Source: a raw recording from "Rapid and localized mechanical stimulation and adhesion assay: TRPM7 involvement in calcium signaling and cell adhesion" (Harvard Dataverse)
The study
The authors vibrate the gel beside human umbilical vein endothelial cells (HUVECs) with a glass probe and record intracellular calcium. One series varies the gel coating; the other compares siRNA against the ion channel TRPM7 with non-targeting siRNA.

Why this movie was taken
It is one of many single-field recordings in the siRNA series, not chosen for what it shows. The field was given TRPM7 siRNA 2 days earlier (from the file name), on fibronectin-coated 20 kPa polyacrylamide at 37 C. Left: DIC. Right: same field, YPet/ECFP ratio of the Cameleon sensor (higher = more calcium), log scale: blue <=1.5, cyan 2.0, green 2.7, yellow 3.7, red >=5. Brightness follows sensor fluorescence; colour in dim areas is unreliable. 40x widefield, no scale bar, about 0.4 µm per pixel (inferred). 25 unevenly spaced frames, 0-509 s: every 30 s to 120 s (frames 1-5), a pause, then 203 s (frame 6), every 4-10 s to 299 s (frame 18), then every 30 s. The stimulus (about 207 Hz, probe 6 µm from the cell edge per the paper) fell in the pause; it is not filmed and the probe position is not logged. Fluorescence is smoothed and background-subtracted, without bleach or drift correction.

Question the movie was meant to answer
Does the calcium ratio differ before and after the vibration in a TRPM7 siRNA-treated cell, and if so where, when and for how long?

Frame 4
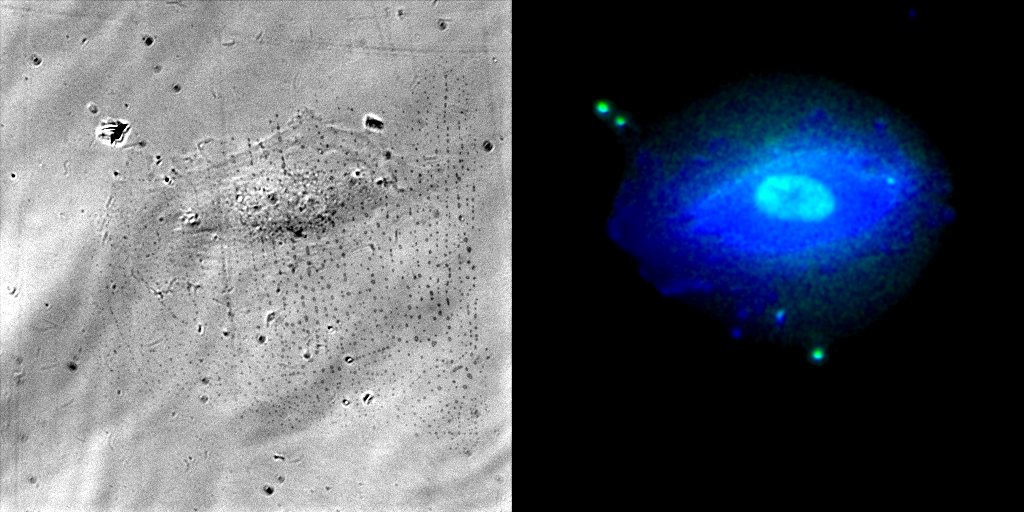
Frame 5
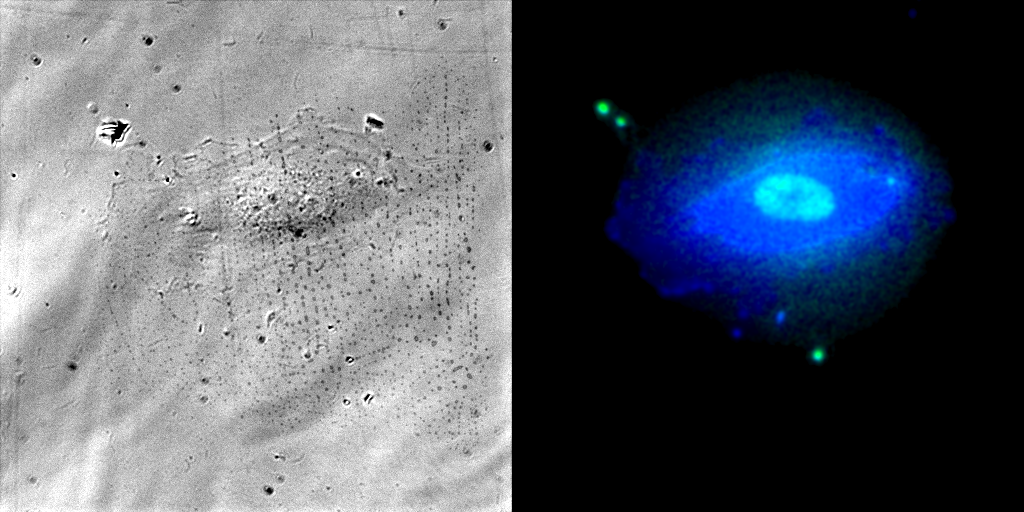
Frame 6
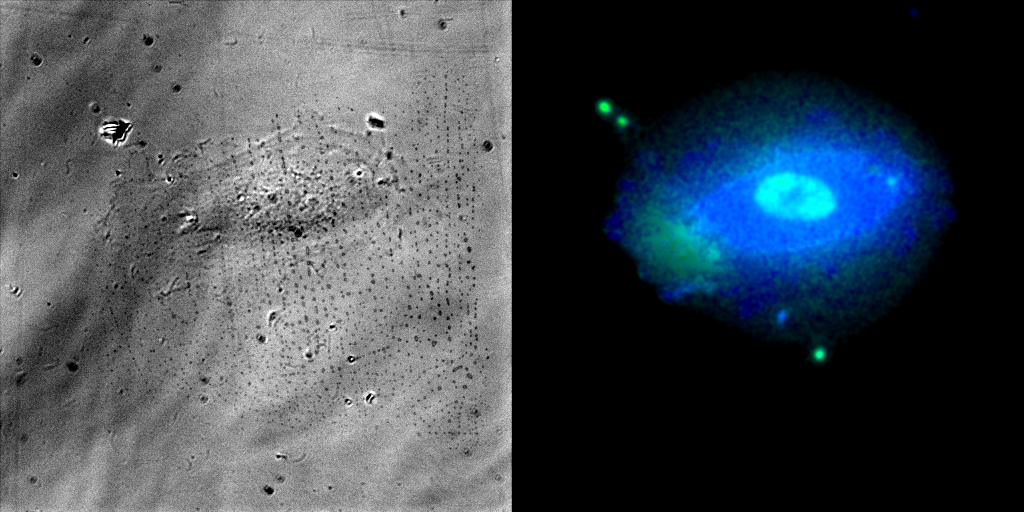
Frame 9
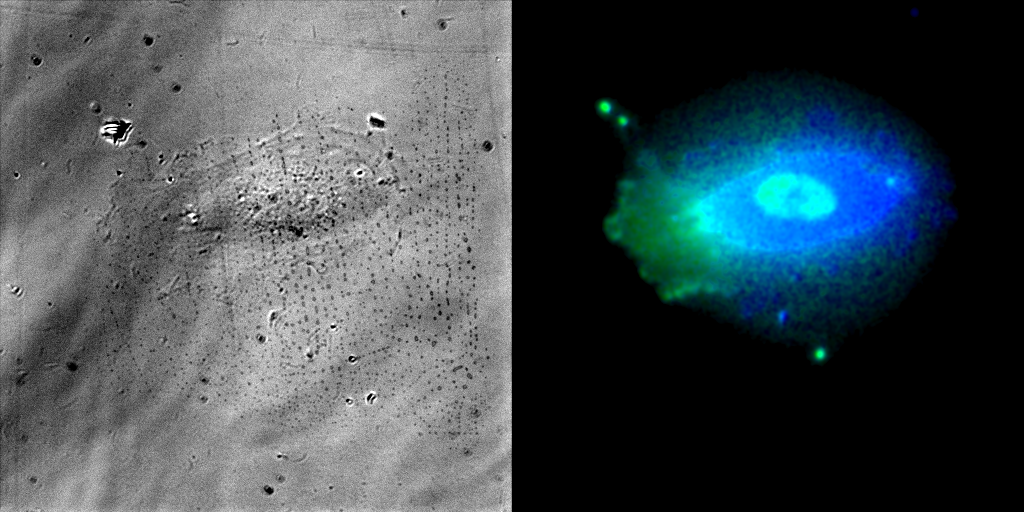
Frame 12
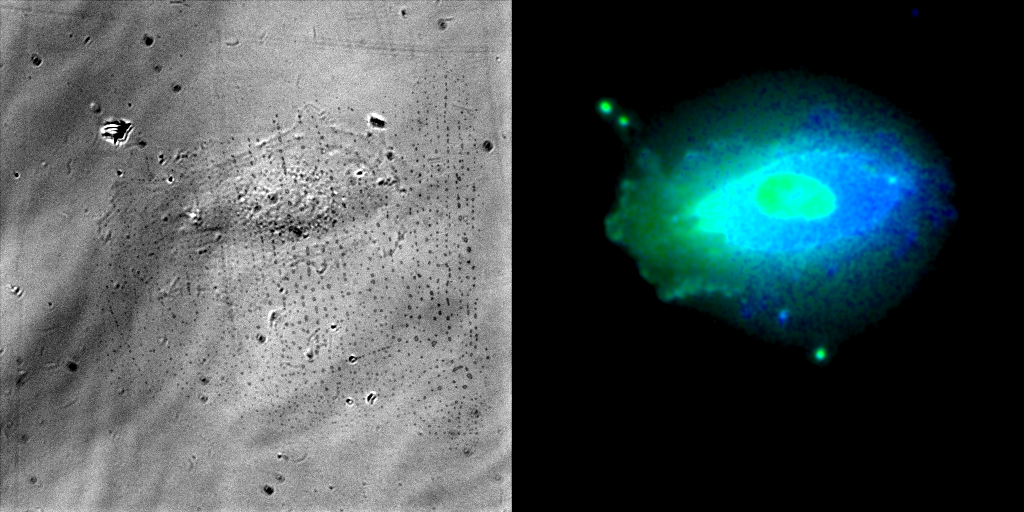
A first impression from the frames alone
The local calcium rise keeps growing on film after the pause that contained the vibration. Seen: the lamella is at the scale floor in frames 1-5 and about 2.0-2.1 in frame 6. It then climbs to about 2.3-2.4, fills the lamella and spreads inward over later frames. Established: entry through a channel gated only during the force should stop when the force stops, after which pumps dominate. Inference: entry or release outlasted the stimulus, through slow channel inactivation, second-messenger gating, a slowly sealing membrane leak, or store release that triggered entry. It happened despite TRPM7 siRNA, but knockdown was not measured. The stimulus end time is not logged, so 'after the stimulus' is bounded only by the pause.

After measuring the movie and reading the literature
Calcium rise outlasts a split-second mechanical jolt
In this one cell, calcium at one end kept climbing for 10-25 seconds after filming resumed following a brief vibration of the gel, and then crept across the cell, which suggests that the calcium supply stayed on after the push had ended; four comparable events did not show this climb at their hot spot.

The tests that would settle the cause, a logged stimulus time and drugs or dye on this cell, cannot be run from the movie, and 4 of the 5 scorable events do not show the effect at their hot spot. The claim is therefore about one cell.

That cell was quiet for two minutes. When imaging resumed, calcium was already raised in a patch inside the lamella and kept climbing: mean increase 0.35 at 203 s, 0.67 at 213 s and 0.73 at 223 s, against baseline scatter of 0.004, then a plateau to about 249 s and near-complete recovery. All 124 lamella blocks were higher at 213 s than at 203 s. The rise appears per pixel and in dim, middle and bright lamella alike, with post-pause values away from both ends of the scale; drift, focus and repeated frames do not explain it. The observation is confirmed.

Redistribution is a poor account. The first hot spot and discs of 10, 20 and 30 µm around it rose together, whereas a fixed spreading pulse would lower its centre. The maximum moved outward to the free edge while a graded front crept inward to the nucleus and far end.

The force was probably over: gel motion was characterised to 180 ms, the probe was lifted before imaging resumed, and the authors state that no vibration remains a few seconds later. So supply most likely outlasted force here (about 0.85). Why is untested.

Elsewhere, three TRPM7 siRNA cells and one non-targeting stimulus had their hottest spot highest in the first frame, falling at once. Weaker surrounding growth occurs in D2-C4, and within baseline noise in D2-C7; whole-cell means rise in D2-C4 and the non-targeting cell. Three further stimuli could not be scored. Imaging may simply have resumed sooner in this cell, though its plateau is also longer. A pre-stimulus jump in a non-targeting cell shows that spontaneous rises exist. Nothing links the effect to TRPM7.

The nearest known work, PMC3203865, used the same cells and a similar rig: responses needed external calcium, and blocking stores or phospholipase C left mostly local ones. That favours entry plus IP3-driven release for the cell-wide spread, less clearly for the local climb. Astrocytes after a 15 ms pulse also peak seconds later, and micro-injured osteoblasts peak after tip release, so a slowly sealing leak stays open. The source paper plots a typical time course but scored only the maximum. What remains new is one timed example, of modest interest.

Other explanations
(a) Slowly sealing membrane leak or micro-injury. For: longest lamella plateau of the five scorable events; about 50% strain, slightly above cell-injury studies; micro-injured osteoblasts peak after tip release. Against: probe set beside, not on, the cell; no lamella brightness loss; recovery within about 2 min. Not excluded; about 0.2. 
(b) Lasting channel activity or residual strain. For: in astrocytes calcium is far delayed from the end of a ms shear pulse and the authors propose relaxing cytoskeletal stress. Untested here; about 0.2. 
(c) Autocrine ATP or another diffusing messenger. Inference, untested; about 0.1, overlapping PLC/IP3. 
(d) Probe still vibrating or being withdrawn in frames 6-9. Against: Methods and Discussion, steady DIC. Stimulus time unlogged; about 0.08. 
(e) Spread of a fixed pulse, or sensor lag. A sublinear sensor could make spreading raise a regional mean, but the initial hot spot itself rises and ratios are far below the scale top. Lag of a few seconds could add to the first step, not a 45 s plateau (established knowledge). About 0.04. 
(f) Spontaneous rise coinciding with the pause. Against: flat 120 s baseline. No unstimulated control; about 0.03. 
Sampling: imaging may have resumed sooner after the stimulus here, exposing a rising phase missed elsewhere. This would explain '1 of 5' without any special biology; it does not explain the longer plateau.

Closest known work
Nearest: PMC3203865 (opened in passages). Same laboratory, HUVECs, same sensor type, 140 Hz lateral probe; 80% global and 20% local responses, near/middle/far time courses in Fig 2, EGTA, Gd3+, thapsigargin and U73122 effects. Left as new here: one timed example of a lamella rise continuing 10-25 s after imaging resumed, in a TRPM7 siRNA cell. Its Fig 2 may already show similar timing; I could not see it. 
PMC4422584 (source, opened in passages): same rig and cells; transient near the probe. 
PMC5864927 (opened in passages): 15 ms shear on astrocytes; peaks about 4 s at the strained edge, about 10 s in the body; rise far delayed from stimulus end. Same principle, other cell, faster. 
PMC4168753 (opened in passages): AFM on osteoblasts; deformation-only rise tracks contact time, micro-injury rise peaks after tip release. Other cell, direct contact.

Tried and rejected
Could display processing or averaging have produced it? Unlikely: growth is present per pixel, in all three brightness thirds and in 124 of 124 blocks, and post-pause values are off both ends of the scale. Floor clipping hides true baseline, so the 120->203 s jump is a lower bound, but not the later growth. Raw channels are unavailable, so smoothing and per-frame background subtraction could not be redone. 
Rejected: drift, defocus, brightness change, duplicate frames; late choice of ROI; fixed-pulse spread. 
Rejected as general: 4 of 5 scorable events fall at the hot spot. 
Not supported as TRPM7-specific: 1 of 4 scorable TRPM7 siRNA events grows; only 1 scorable non-targeting event. 
Adverse or unexplained measurements: D1-C5 has a second local rise about 104-134 s after resuming and an upward baseline drift; D2-C7 has a slow rise over minutes that starts from a falling baseline, so slow calcium changes also occur without clear link to the stimulus; NONTARG D1-C1 shows a baseline jump before its first stimulus (2.00->2.34 cell mean), so spontaneous rises exist in this dataset. In NONTARG D1-C1 2nd, picking the largest later increase gives a dim spot peaking at +19 s (1.35), judged noise-prone. 
Searches found no closer case than those cited.

